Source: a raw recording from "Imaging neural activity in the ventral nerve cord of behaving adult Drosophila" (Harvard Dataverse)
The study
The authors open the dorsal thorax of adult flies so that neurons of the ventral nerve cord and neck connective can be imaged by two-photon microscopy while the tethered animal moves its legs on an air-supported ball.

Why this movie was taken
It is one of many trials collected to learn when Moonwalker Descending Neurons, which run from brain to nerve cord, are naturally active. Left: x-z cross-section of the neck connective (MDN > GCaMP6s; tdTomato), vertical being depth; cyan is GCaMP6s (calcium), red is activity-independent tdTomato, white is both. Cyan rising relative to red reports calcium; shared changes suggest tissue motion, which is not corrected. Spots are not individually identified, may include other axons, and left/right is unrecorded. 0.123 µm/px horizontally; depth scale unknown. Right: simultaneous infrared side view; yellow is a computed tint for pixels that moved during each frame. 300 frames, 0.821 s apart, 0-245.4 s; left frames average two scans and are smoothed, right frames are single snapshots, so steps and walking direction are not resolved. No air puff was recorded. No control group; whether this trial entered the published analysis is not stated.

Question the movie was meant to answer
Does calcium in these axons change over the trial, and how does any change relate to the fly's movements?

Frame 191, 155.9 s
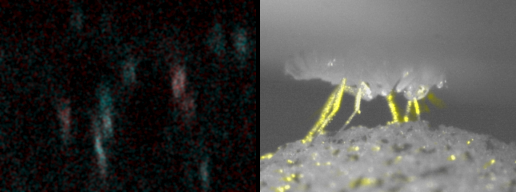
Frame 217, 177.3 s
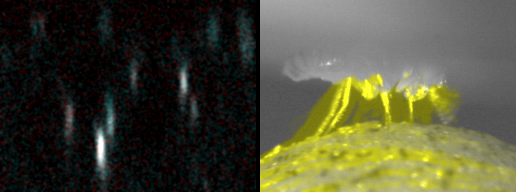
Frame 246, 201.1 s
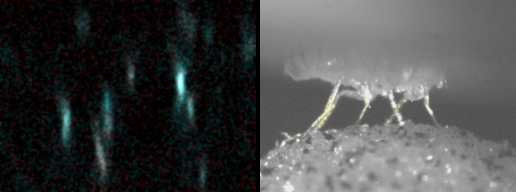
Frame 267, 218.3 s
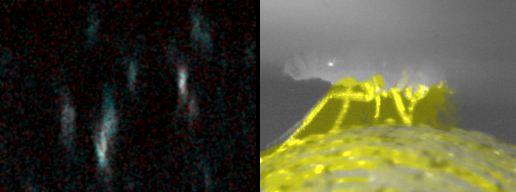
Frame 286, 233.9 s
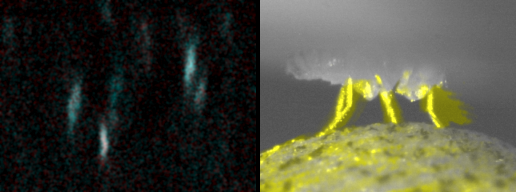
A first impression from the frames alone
Candidate Moonwalker axons hold raised calcium for many seconds while the fly stands still, in two separate pauses. Seen: both lateral axons are strongly GCaMP6s-rich at 160.9 and 168.3 s, and again at 201.1, 202.7 and 210.1 s, while legs and ball are almost motionless. Vigorous walking on either side (153.5, 182.2-196.2, 224.1 s) goes with a tdTomato lean. Known: activating these neurons drives backward walking, so their strongest state would be expected during movement. Inference: the plateau is too long for one decaying burst, so firing probably continues, as a stop or hold command, a withheld backward-walking drive, or input linked to standing. The axons may not be Moonwalker neurons, and there are only two such pauses.

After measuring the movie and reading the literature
Probable backward-walking fibres stay active during long stops
In one fly, nerve fibres that are probably the "walk backward" command fibres carried a raised calcium signal for about 11 to 23 seconds in all three long motionless pauses seen, but not in three of its five short pauses, and in a second fly, which never paused for long, the signal fell during five of six short pauses.

Moonwalker Descending Neurons make flies walk backwards, so their calcium should be high when legs move. The first reader saw the lateral axon pair brighten while the fly stood. The pixels agree. In still frames the lateral GCaMP/tdTomato ratio is about 2.6 times that of moving frames, lateral tdTomato changes by 5-10%, and the mid and dorsal axons stay flat. Raw, unregistered values still give a 1.6-1.8-fold rise.

The counts set the limits. In fly 1 (two trials) the ratio passes twice the median in 5 of 8 pauses: all 3 long ones, but 2 of 5 short ones. In fly 2 there are no long pauses, and the ratio falls during 5 of 6 short ones. The claim is therefore about long pauses in one fly; other flies are untested for long pauses and unsupportive for short ones.

In those three pauses the signal stays above twice the median for 11.5, 15.6 and 23 s. Indicator decay alone does not explain this. Even with a 6.9 s decay, the slowest fitted outside the long pauses, inferred drive exceeds the 75th percentile of moving frames for 60-93% of each pause. Continued firing is an inference from that model; repeated bursts would look the same.

It is not a label for standing. The axons also burst outside full stops, the signal fades while the fly stands unchanged, and one 6-frame pause (f286-291 of 1254) has none. Nor is it simply a stop command: calcium rises mainly after one stop and before another.

What it means is untested. I favour a backward or retreat drive that does not reach stepping, because it is below threshold or opposed by a brake. BRK neurons can suppress MDN-driven backward walking even in headless flies, and MDN contacts Pair1, which arrests walking. The ball creeps in the backward-walking direction in the three long pauses, but the creep does not follow calcium, is absent in the pause with the highest ratio, and comes with abdominal movement in one pause, so it does not establish a backward push. The axons are not traced; identity rests on the driver line and left-right synchrony like that published.

The nearest paper is the source itself. It reports that MDN activity onsets precede brief backward walking, with a detector that reduces a plateau to its onset. I found no report of sustained natural MDN activity in standing adults, but the paper's example traces and movies could not be viewed. Pause-aligned analysis of the remaining trials with ball velocity is the next test.

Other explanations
1. Motion, focus, blur, display scaling. For: tissue moves; mid-axon tdTomato changes with plane (0.97 to 1.21 into pause 1, 0.62 to 0.84 into pause 2). Against: its G/R stays 1.02-1.11; lateral tdTomato changes by about 10%; black-clipped pixel fractions are similar; a still pause without signal exists (f286-291). About 3%.
2. Slow indicator decay after one burst. For: in pause 2 and in 1254 the rise starts before immobility; some fly-2 transients decay at up to 6.9 s. Against: 6.5 s climb after the stop in pause 1; residual drive even with tau 6.9 s. Repeated bursts cannot be separated from steady firing. About 10%. It fits fly 2's falling pauses well.
3. Stop command. For: rise leads the stop in pause 2 and some 1254 pauses; MDN contacts Pair1, whose activation arrests walking. Against: rise follows the stop in pause 1; no rise at the f286 stop. About 15%.
4. Hold, arousal or postural input. For: duration, posture settling. Against: fades while the fly stands; weak or absent in 3 of 5 short fly-1 pauses; falls in 5 of 6 fly-2 pauses. About 25%.
5. Axons other than MDN: spots not identified. About 15%.
Rivals overlap and need not sum to one.

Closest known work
Nearest: PMC6197219 (opened; source). Same neurons and preparation, MDN events before brief backward walking. Left as new: prolonged activity during standing, in one fly.
Others, all opened in passages only:
PMC8298091: adult MDN and Pair1 are synaptic partners; Pair1 activation arrests walking. Differs: no natural MDN activity in the passages read.
PMC6097840: larval MDN halts forward and drives backward crawling. Differs: larva.
PMC13001486 (preprint): with Inx8 knockdown, MDN activation gives pausing. Same: MDN activity without backward stepping. Differs: perturbed, optogenetic.
PMC11446846: BRK neurons suppress MDN-driven backward walking, also in headless flies. Same: a brake that could hide MDN drive. Differs: imposed coactivation.
PMC9605690: a very small fraction of descending neurons encode resting; backward walking not analysed. Differs: not shown to be MDN.
PMC10076225: some ascending neurons encode resting. Differs: ascending cells.
PMC11186778: optogenetic MDN activation and natural behaviours compared. Differs: other descending neurons recorded.
PMC7710706: leg circuits convert tonic MDN input into steps. Differs: no standing MDN recording in the passages read.

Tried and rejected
- Could the projection, averaging or excerpting produce it? Two-scan averaging (0.82 s) and smoothing cannot make a 10-20 s plateau. Fixed contrast and black clipping can change fold size (1.6-1.8x raw vs about 2.6x corrected) but not create it in one axon pair only. Sections are single x-z planes, so shifts along the axon are not excluded, though tdTomato is nearly constant. Stills missed pause f45-51 and made the link to rest look cleaner than it is.
- Saturation: at most 1.3% of green pixels in a lateral window; no duplicate frames.
- Strict rest signal: rejected.
- Walking direction from snapshots: matching works when still (median correlation 1.0), fails when moving (0.39); a first attempt crashed.
- Ball creep as backward push: not established.
- 1254: observed difference 1.33 against a largest shift of 1.29, a narrow margin. Fly 2: still/moving p=0.13 and 0.028; the latter comes from 8 still frames, mostly one early falling pause, and lateral tdTomato also rises 1.2-1.3x. Not counted as replication.

